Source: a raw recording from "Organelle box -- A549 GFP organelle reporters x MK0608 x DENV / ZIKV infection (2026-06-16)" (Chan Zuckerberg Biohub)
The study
Live A549 human lung adenocarcinoma cells carrying a GFP organelle marker and an mCherry virus reporter are filmed with or without dengue or Zika virus, and with the viral replication inhibitor MK-0608 or its solvent DMSO. The collection allows infected and uninfected, drug and vehicle wells to be compared.

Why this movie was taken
It is one of 16 fields of the dengue plus DMSO condition for this marker; nobody chose it for what it shows. Top left: GFP-TOMM20 (mitochondrial outer membrane), maximum projection that may not span the whole cell depth. Top right: label-free phase, one plane. Bottom left: mCherry pAL40, a dengue infection sensor; from general knowledge, such sensors are anchored in the endoplasmic reticulum and designed to enter the nucleus when the viral protease cuts them. Bottom right: merge, GFP green, mCherry magenta. Spinning-disk confocal, 0.353 µm per pixel. Four frames, at 0, 6, 12 and 18 h after the first; virus was added a few hours before filming, dose not given. Cells can move, divide or detach unseen between frames. Contrast is fixed, gamma 0.7; brightest parts can saturate. Bleaching, drift and focus are uncorrected.

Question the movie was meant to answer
Do sensor location, mitochondrial arrangement and cell appearance change over 18 h in this virus-exposed, vehicle-treated well, and if so when and in which cells?

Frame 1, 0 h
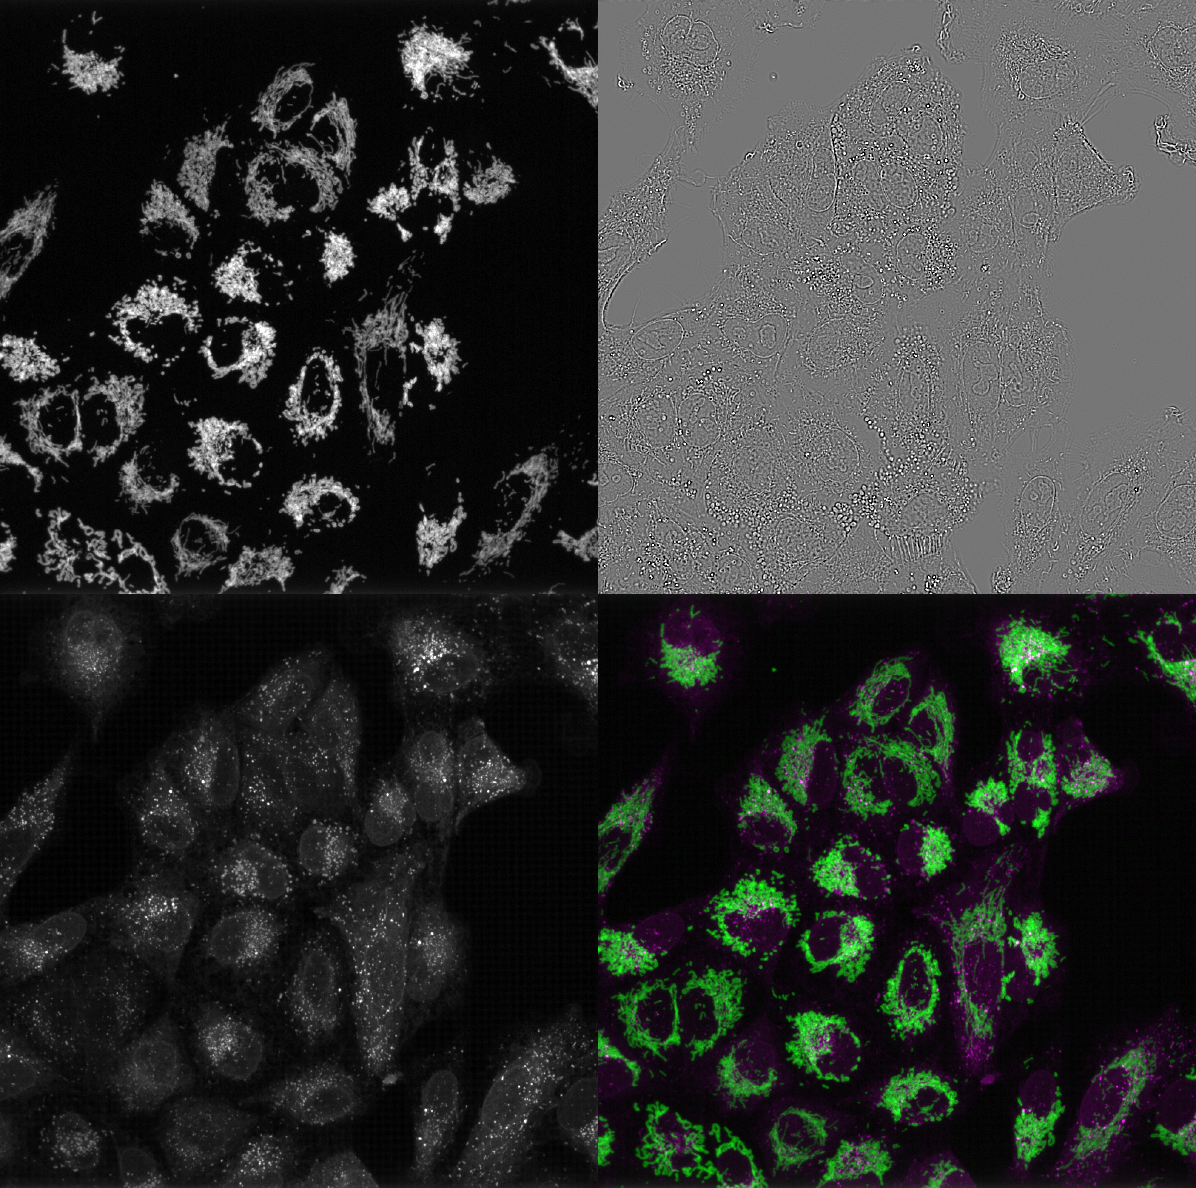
These A549 cells are lung epithelial cells in which dengue, if it gets in, would translate its genome on the endoplasmic reticulum (ER) and copy it in remodelled ER membranes. The viral NS2B-NS3 protease cuts the polyprotein there, and the pAL40 sensor is presumably built to be cut too, freeing mCherry to enter the nucleus. A nucleus that becomes brighter than its cytoplasm would therefore report protease activity. TOMM20 outlines mitochondria, which contact the ER and, in other dengue studies, elongate (PMC12469820) or, in A549 cells, lose fusion because the protease cuts mitofusins (PMC4696832). DMSO should leave replication unblocked.

At this point, a few hours after virus addition, no cell shows a strongly filled nucleus. The sensor is spread dimly through cells and traces a thin rim around many nuclei, as intact sensor held in the ER and nuclear envelope should. It also sits in puncta, many beside the nucleus; these are possibly lysosomes, where mCherry keeps its fluorescence (PMC3931630). Several nuclei carry a faint haze about equal to or slightly above their cytoplasm; uninfected wells show the same haze, so it is baseline rather than early infection. Mitochondria already differ between cells: spread cells hold long tubules, many others pack them to one side of or around the nucleus, and one cell near the lower left edge has thick, widely spaced, looping tubules. The cells are flat and attached, and many are rich in round, refractile granules, perhaps lipid droplets or lamellar bodies. This variety precedes any visible sensor response, so it cannot be credited to infection.

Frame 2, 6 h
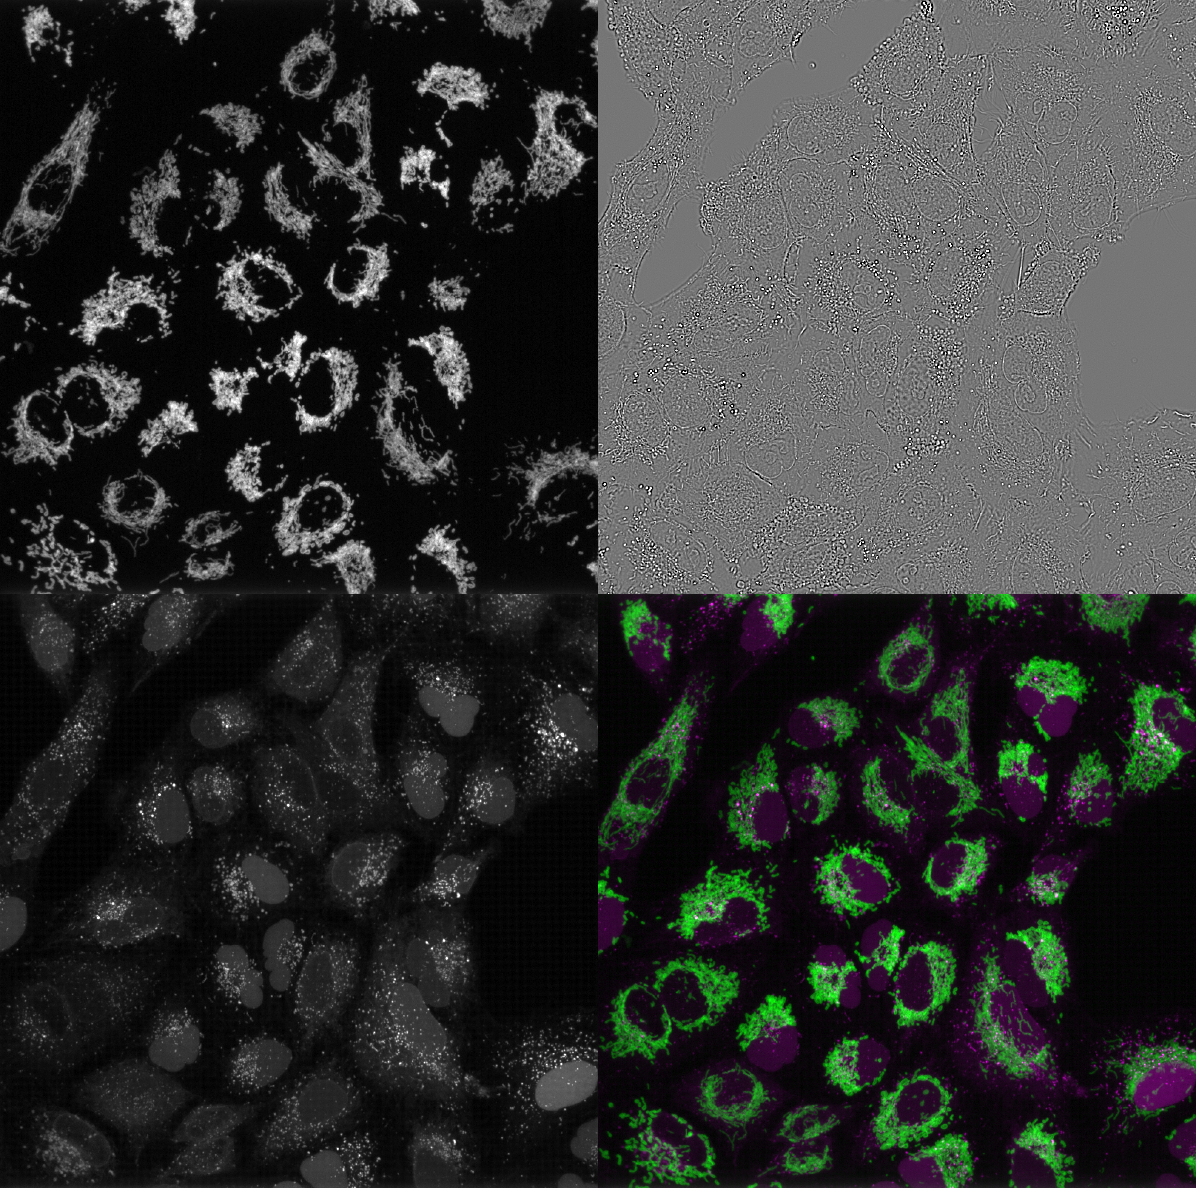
Dengue protease has probably become active in many of these cells, which would mean the viral genome has been translated there. The mCherry sensor now fills roughly half the nuclei evenly and above their cytoplasm, most strongly in a spread cell at the lower right edge; no nucleus fills this way in two uninfected DMSO fields. That cell's cytoplasm is bright too, so higher sensor expression may contribute. Cytoplasmic puncta persist, as expected if they are a separate pool, such as lysosomal mCherry.

The response is uneven: the neighbouring pair at the lower left, the cell with thick mitochondria and several spindle-shaped cells lack clear filling, perhaps because they are uninfected or at an earlier stage.

Many filled nuclei are indented or lobed, with mitochondria packed into the hollow. In A549 cells infected with the related West Nile and Zika viruses, replication vesicles and altered ER gather on one side of the nucleus at the microtubule-organizing centre (PMC13288479), and such a mass might sit in the hollow. However, lobed nuclei and one-sided packing were already present at 0 h and also occur in uninfected wells, so this shape is partly a trait of the line. A large responding cell on the right keeps long tubules, so sensor release does not require mitochondrial collapse. The cells remain flat and attached, without obvious widespread death.

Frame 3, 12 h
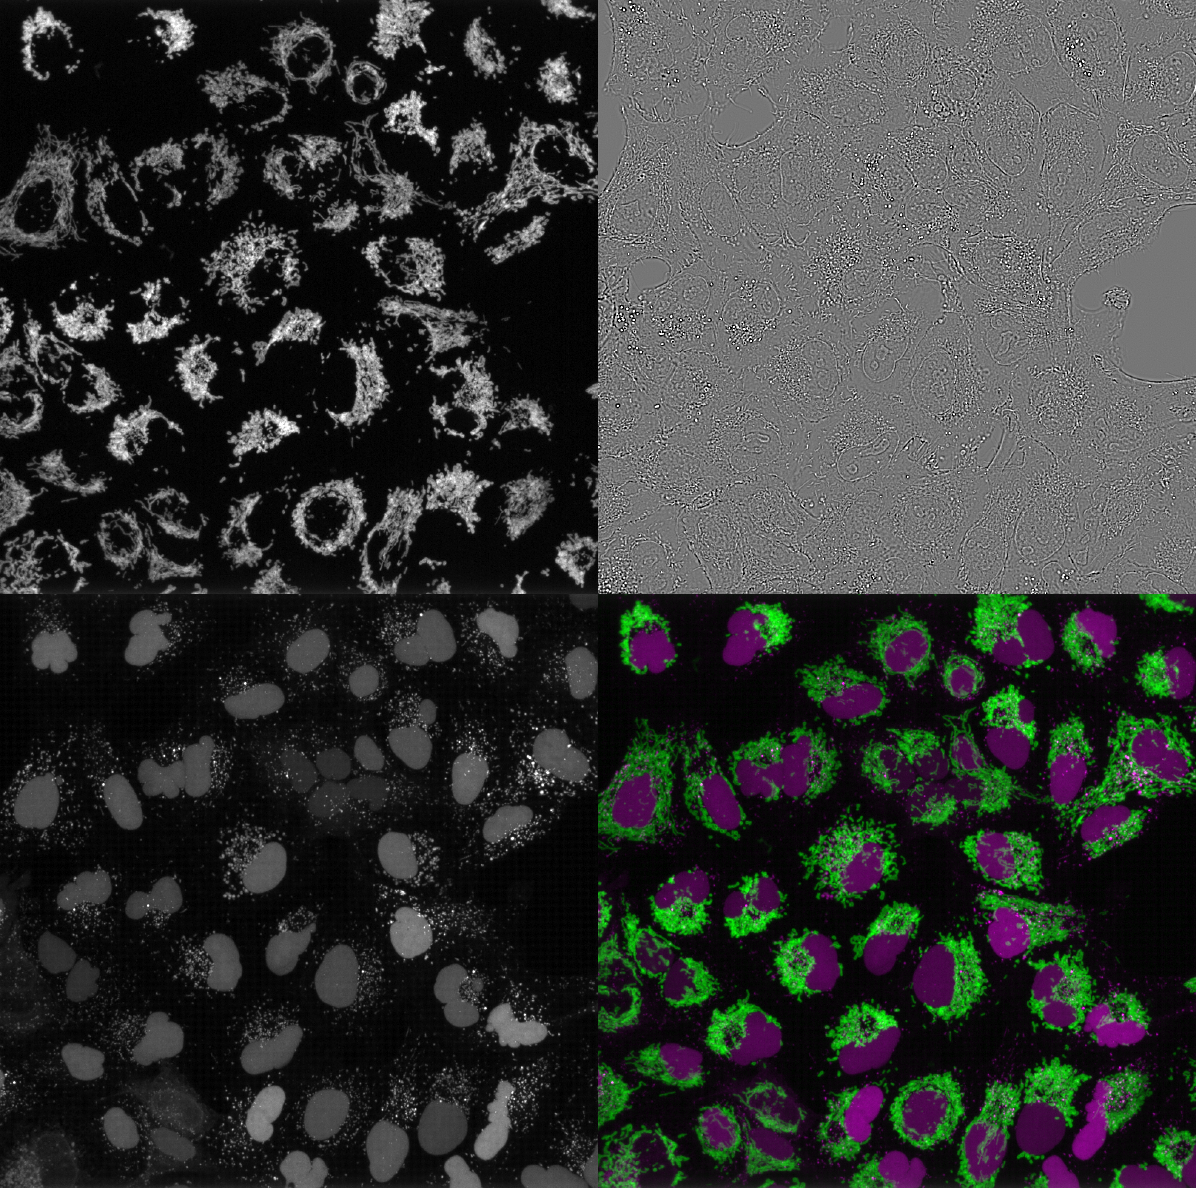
Dengue protease has probably now cut most of the sensor in most cells. More than four in five nuclei are evenly filled with mCherry, and the cytoplasm around them has darkened to little more than puncta, as expected if the ER-bound pool is being used up rather than the cells simply making more reporter. The responding share rose from about half to this level between 6 and 12 h, so late responders were probably in an earlier stage of the first infection round. In U2OS cells a similar dengue reporter starts moving about 8 h after infection and reaches half its maximum near 14 h (PMC9640912), so reinfection by new virus seems less necessary.

In the upper middle, four small, closely grouped nuclei are only partly filled, two to three times brighter than the nuclei there at 6 h, with cytoplasm still hazy. They occupy the place of two large, unfilled, weakly expressing cells seen at 6 h, so they are probably their recent daughters, caught part-way through the response. A touching pair at the left is also dim, but its cytoplasm is dark; those cells have apparently cut what little sensor they had. Cells at the left edge and the cell with thick mitochondria keep hazy cytoplasm and unfilled nuclei.

Many responding cells have kidney-shaped or lobed nuclei, and in several the mitochondria ring a clear hollow beside the nucleus, possibly holding replication membranes or the Golgi. Others keep long tubules. The layer has closed much of its gaps, with a cell pushing a thin lamella, tipped by a ruffled knob, into the one that remains; widespread death is absent.

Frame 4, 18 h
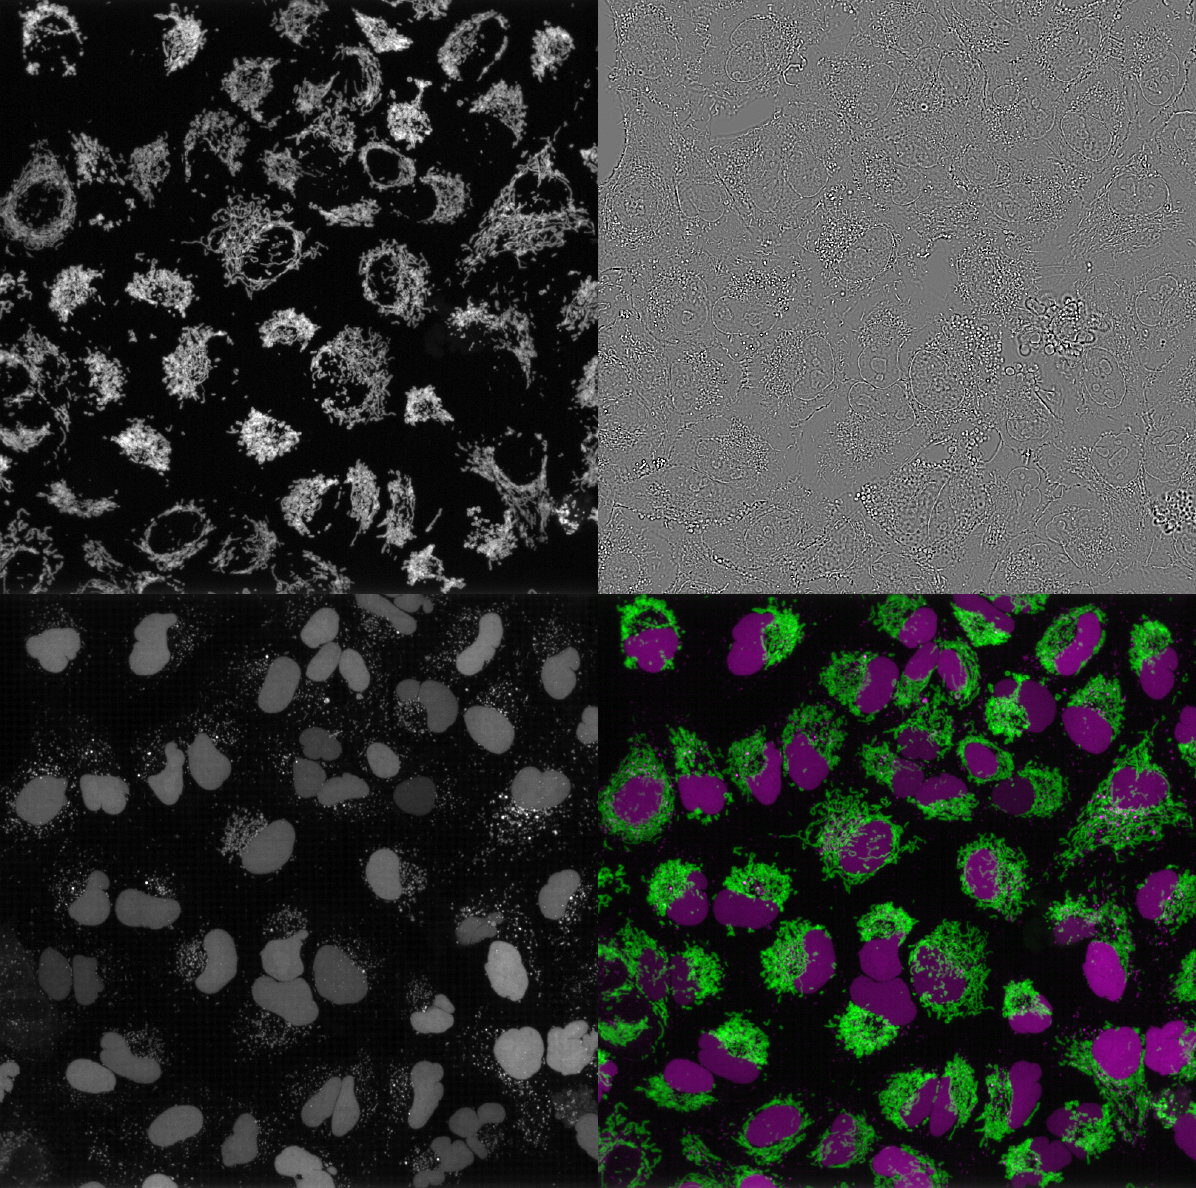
Sensor cutting has largely run its course: nearly every nucleus holds mCherry above a dark, punctate cytoplasm, much as at 12 h. Filled nuclei are only about an eighth brighter, so little intact sensor probably remains and newly made sensor is probably cut as it appears. This plateau cannot show whether viral replication is still rising. The puncta together have lost about a quarter of their signal since 12 h, as if their supply has dropped. In the upper-middle cluster, several nuclei are now fuller and the cytoplasm has cleared, fitting late responders better than resistant cells. One nucleus there and the pair at the left stay dim, but far above their dark cytoplasm, so these cells have responded with little sensor to release. Only cells at the left edge keep hazy sensor around unfilled nuclei, perhaps with little or no infection.

The first clearly dying cell appears on the right: it blebs violently, as in apoptosis, above a small, irregular, sensor-filled nucleus that may be its own. A second, at the lower right edge, is rounded and granular, with clumped mitochondria and hazy sensor but no filled nucleus in view. Infection is a plausible cause for the first; for the second the sensor gives no support, and a similar granular body appears in an uninfected well. Most cells stay attached, and the large gap has nearly closed.

Mitochondria still cap indented nuclei in many cells. The large central cell has longer tubules than at 12 h, but a cell in that position also had longer ones at 6 h, so this looks like fluctuation rather than steady elongation, and it is not shared across the layer.

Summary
Dengue translates its genome on the ER, where its protease matures the viral proteins; that protease presumably also cuts the ER-anchored pAL40 sensor, letting mCherry move into the nucleus. At 0 h the sensor was dim, punctate and rimmed many nuclei, with none strongly filled. By 6 h about half the nuclei were filled, and by 12 h more than four in five, while the cytoplasm darkened to puncta, as expected if the intact pool was being used up. At 18 h the pattern had levelled off: partly filled nuclei in the upper-middle cluster had filled further, dim nuclei elsewhere belonged to cells with little sensor, and only cells at the left edge kept hazy sensor around unfilled nuclei. This spread of timings fits one infection round starting at different moments better than reinfection. Mitochondria varied from the start and kept mixed forms, many capping indented nuclei. The layer grew denser and stayed mostly attached; one cell blebbed and another was rounded and granular at 18 h.

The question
The movie, read with its controls, answers the question for the sensor. Relocation began between 0 and 6 h in about half the cells, reached most by 12 h and changed little by 18 h, with exceptions at the left edge and delay in the upper-middle cluster. Two fields of the uninfected DMSO well keep hazy, unfilled nuclei through 18 h, and two more fields of this dengue well fill as here, so the response belongs to virus exposure. One dengue field with MK-0608 fills later: none clearly at 6 h, a minority at 12 h, and many but not all at 18 h. Each condition is one well, so differences in size are tentative. Mitochondrial change is not shown: capped, short and tubular forms were present at 0 h and in uninfected wells, and average network length stayed within the uninfected range. Cell appearance shifted toward crowding, also seen without virus, and two damaged cells at 18 h, which cannot be assigned to dengue.

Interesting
1. Many responding nuclei are kidney-shaped or lobed, with mitochondria and mCherry puncta in the hollow. Such nuclei also occur at 0 h and in uninfected wells, so the line makes them without virus; filling simply makes the outline easier to see. Replication membranes or a Golgi-centrosome region might still deepen the hollow. Staining double-stranded RNA, NS3, Golgi and lamin, and scoring lobing with a nuclear dye in all wells, would test it.

2. The puncta outlast the diffuse cytoplasmic sensor but do not stay constant: their total signal at 18 h is about a third below 0 h despite more cells, while it rises in uninfected fields. They may be lysosomal mCherry that is no longer replenished once new sensor goes to the nucleus. Confidence is moderate that they are a slower pool, low on their identity; focus was not controlled. LAMP1 staining and a sensor with a mutated cut site would help.

3. The field holds visibly more nuclei at 18 h than at 0 h. In the upper middle, two large, weakly expressing cells at 6 h are replaced by four small, dim nuclei at 12 h, as if both divided and the daughters inherited little sensor. Virus-exposed cells therefore probably still divide, but migration could contribute and no mitosis was caught. Confidence is moderate for this group, low for the field; imaging every 10 minutes with lineage tracking, and EdU labelling, would separate these.

